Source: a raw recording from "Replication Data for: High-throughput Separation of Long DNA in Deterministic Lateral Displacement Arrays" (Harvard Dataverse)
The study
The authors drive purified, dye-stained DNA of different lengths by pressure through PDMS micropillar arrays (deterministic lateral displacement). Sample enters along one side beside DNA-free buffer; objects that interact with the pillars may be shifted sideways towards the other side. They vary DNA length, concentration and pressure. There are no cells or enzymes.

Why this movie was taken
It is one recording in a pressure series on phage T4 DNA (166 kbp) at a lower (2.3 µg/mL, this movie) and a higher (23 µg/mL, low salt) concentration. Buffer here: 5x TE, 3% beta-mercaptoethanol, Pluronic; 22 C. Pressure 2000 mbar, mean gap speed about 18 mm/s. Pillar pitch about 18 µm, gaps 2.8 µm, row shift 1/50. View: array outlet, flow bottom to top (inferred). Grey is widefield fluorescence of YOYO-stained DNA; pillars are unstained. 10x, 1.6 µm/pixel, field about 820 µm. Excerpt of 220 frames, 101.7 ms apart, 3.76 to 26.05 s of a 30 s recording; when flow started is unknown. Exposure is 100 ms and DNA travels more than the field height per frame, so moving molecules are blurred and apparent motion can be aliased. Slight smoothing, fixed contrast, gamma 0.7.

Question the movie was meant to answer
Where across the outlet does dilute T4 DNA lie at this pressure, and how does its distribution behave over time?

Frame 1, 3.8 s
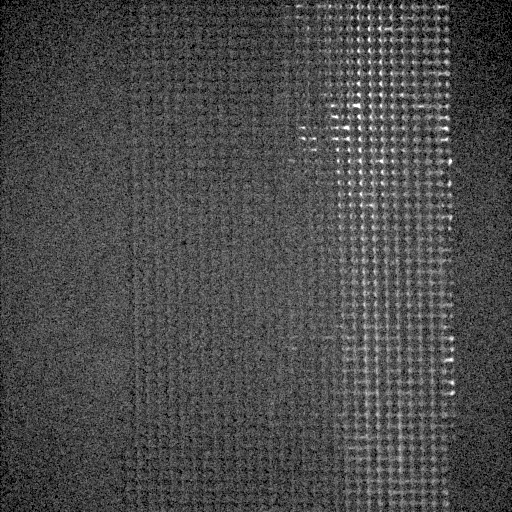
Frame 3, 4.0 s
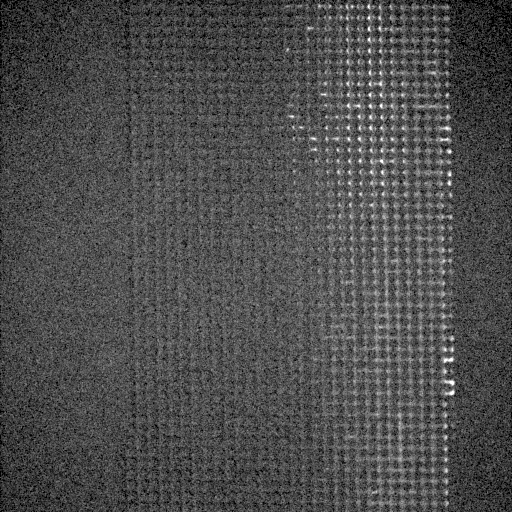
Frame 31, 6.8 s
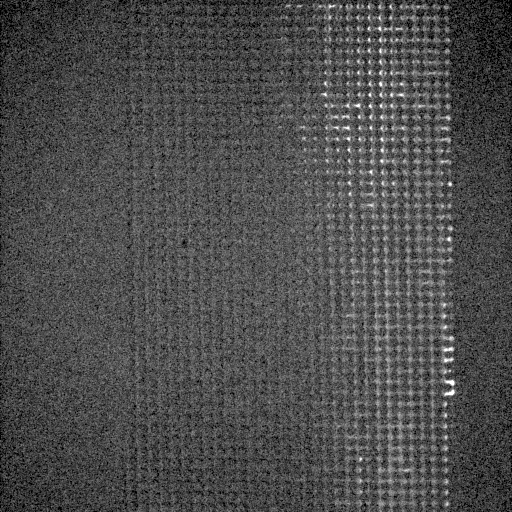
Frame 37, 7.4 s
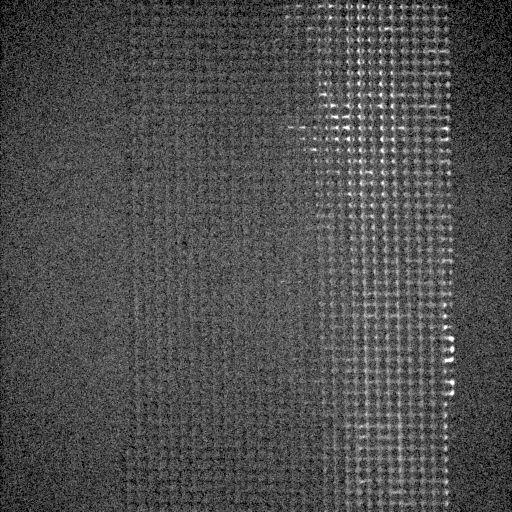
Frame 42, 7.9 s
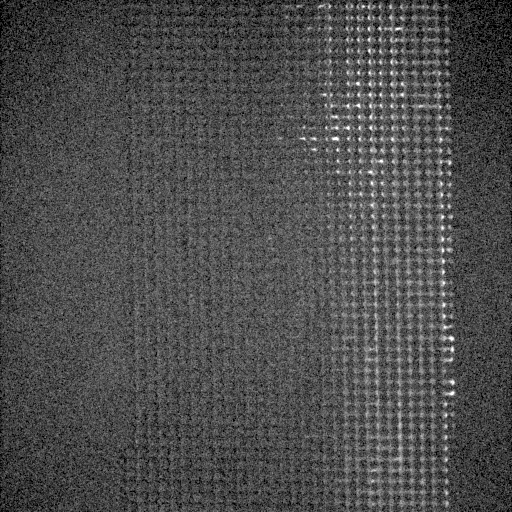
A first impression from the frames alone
The wall deposit sits where the tilted lattice seems to open a new lane beside the wall. Seen: DNA stays at the same wall sites throughout. Upstream of them the outermost bright lane lies slightly further from the wall; at the deposit, and downstream of it, an additional lane lies outside that one. The lattice leans by about one column over the 46 rows in view. Established geometry: with a 1/50 row shift, a lane must appear or disappear at a wall about every 50 rows. Inference: the deposit marks the upstream end of a new wall lane, a likely corner or slow pocket where long DNA could snag. This would explain its position, its steady mean load, and why pulses in the adjacent wall lane make it flare. It also predicts deposits every 50 rows or so along this wall, which could seed clogging.

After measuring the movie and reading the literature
Snagged DNA near where a wall lane opens
In one of five movies of DNA flowing through a tilted forest of tiny pillars, DNA stays caught shortly after a new lane opens along the side wall, which may be chance, while bright spots further along that lane creep at about 1 to 3 percent of the listed flow speed.

What cannot be shown comes first. The claim that a lane opening causes the deposit needs a brightfield or design overlay, several 50-row repeats, and a replicate in the same buffer. None is available, and of four other movies that show the step, none shows a deposit (0 of 4).

A deterministic lateral displacement array is a pillar lattice tilted slightly against straight side walls, so one wall must gain a column each period while the other loses one. That geometry is visible. Near y=445 the right wall steps outward and an extra gap position appears; at the same height the left wall steps inward. All five movies show such a step.

The deposit is real and stable for 22 s, but in one movie only, and not at the corner. It occupies rows 5, 6, 8, 9 and 10 after the step; rows 1-4 and 7 hold little DNA. A weaker deposit lies at rows 28-30. Placed at random among 40 rows, a six-row deposit would start within the first five rows with probability 0.14, and at least one of two sites would with 0.27. The four other movies also differ in concentration and salt, so their lack of deposits is suggestive, not decisive.

The claimed flaring holds modestly. Upstream wall-lane brightness leads the mean deposit by one frame (r=0.33, 99% null 0.13), strongly in two of five rows and not in one.

The tools also found something the first reader did not list. Downstream of the deposit, compact spots in the new lane step from row to row. Ten tracks of five or more spots were found, none with time reversed, at most four in shuffled data, and none in two control lanes; lagged correlations repeat in both halves of the recording. Speeds are about 170-290 um/s in mid-view and about 520 um/s near the top, against a listed mean gap speed of 18,000 um/s. The new lane is also weakly linked along its length. Whether fluid is slow or strands repeatedly catch and release is untested, and no creep was detected in rows 1-4, upstream of the deposit.

Reading: hooking in a narrow, slow wall lane is plausible (about 0.45), and a chance flaw or aggregate is equally likely (about 0.45). Single frames show both deposit and spots, so averaging did not create them.

The passages of the source paper read or searched do not discuss this. The nearest known work is the DLD review's account of sidewall effects and gradually opening wall gaps (PMC7770818), with blockage near DLD boundaries in PMC11506467. What remains new is a single DNA example and the slow spots.

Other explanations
(1) Chance snag: a local flaw, debris or aggregate on the DNA-rich wall that happens to lie near the step. For: one movie, second site at rows 28-30, 0 of 4 repeats, empty row inside the deposit, chance siting 0.14-0.27. Against: only the slow, weakly linked lane and the wrap-round shape. About 0.45.
(2) Sticking favoured by this sample's buffer (high salt, BME). Could explain 0 of 4 and is compatible with either siting; not separable, since no other movie shares the buffer. 
(3) Artefact (hot pixels, focus, lamp, splice): about 0.02. The deposit follows wall-lane pulses, has pillar-scale shape, and background drift is under 1% (31.8 to 31.5).
(4) Creep as aliasing of fast pulses: unlikely; spots are compact within 100 ms exposures, lag grows with distance, controls show none. Repeated sticking and hopping, instead of slow fluid, is not excluded.

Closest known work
Nearest: PMC7770818 (opened by passages), DLD review, 'Sidewall Effect'. Same: shifted pillars intersect straight sidewalls, side pillars recur periodically, critical size varies along the wall, and the Inglis correction opens the wall gap as G*sqrt(n/N). Differs: about critical size; no retained DNA or lane speed in the passages read.
PMC11506467 (opened by passages): names particle blockage close to boundary interfaces as a difficulty of DLD and corrects the walls to prevent clogging. Differs: cells; no link to rows after an opening lane.
PMC10893274 (opened by passages): same field's pillar arrays, extended DNA stuck at the trailing edge of pillars at high flow. Differs: not a DLD wall step.
PMC10603618 (opened by passages): boundaries may introduce lateral flow, mitigated by boundary structures. No wall deposit found.
PMC9611613: source paper, as above.
Left as new: only one example of DNA retained 5-10 rows after a wall-lane opening, and slow spots in that lane.

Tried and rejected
Flow direction: columns lean left going up, low-pressure DNA (20 mbar) lies at the left wall and dilute 2000 mbar DNA at the right, consistent with upward flow and the right wall as sample side.
Deposit growth or bleaching: none measurable. Dead-end pockets in place of a lane: not supported, spots pass along them.
Smooth acceleration down the new lane: not established; bootstrap intervals overlap and y=117-190 is no faster.
Creep just upstream of the deposit (rows 1-4): no lagged correlation found, so slow flow at the lane's very start is not shown. Passage through the deposit: weak at most (337 to 326 peaks at 0.22 at lag 2; 403 to 370 at 0.26 at lag 4).
A check's wall-lane lag-one column used a window off the lane and was discarded; a check replaces it. Edge peak finding failed for faint rows at 20 and 3000 mbar; the step there rests on images.
Processing: averaging only served display and row means, and the deposit and spots are visible in single frames. Gamma was inverted before measuring; clipping understates deposit variation. A widefield projection cannot say at what depth the DNA sits. The 46-row, 22 s excerpt cannot test a 50-row repeat, nor when the deposit formed.

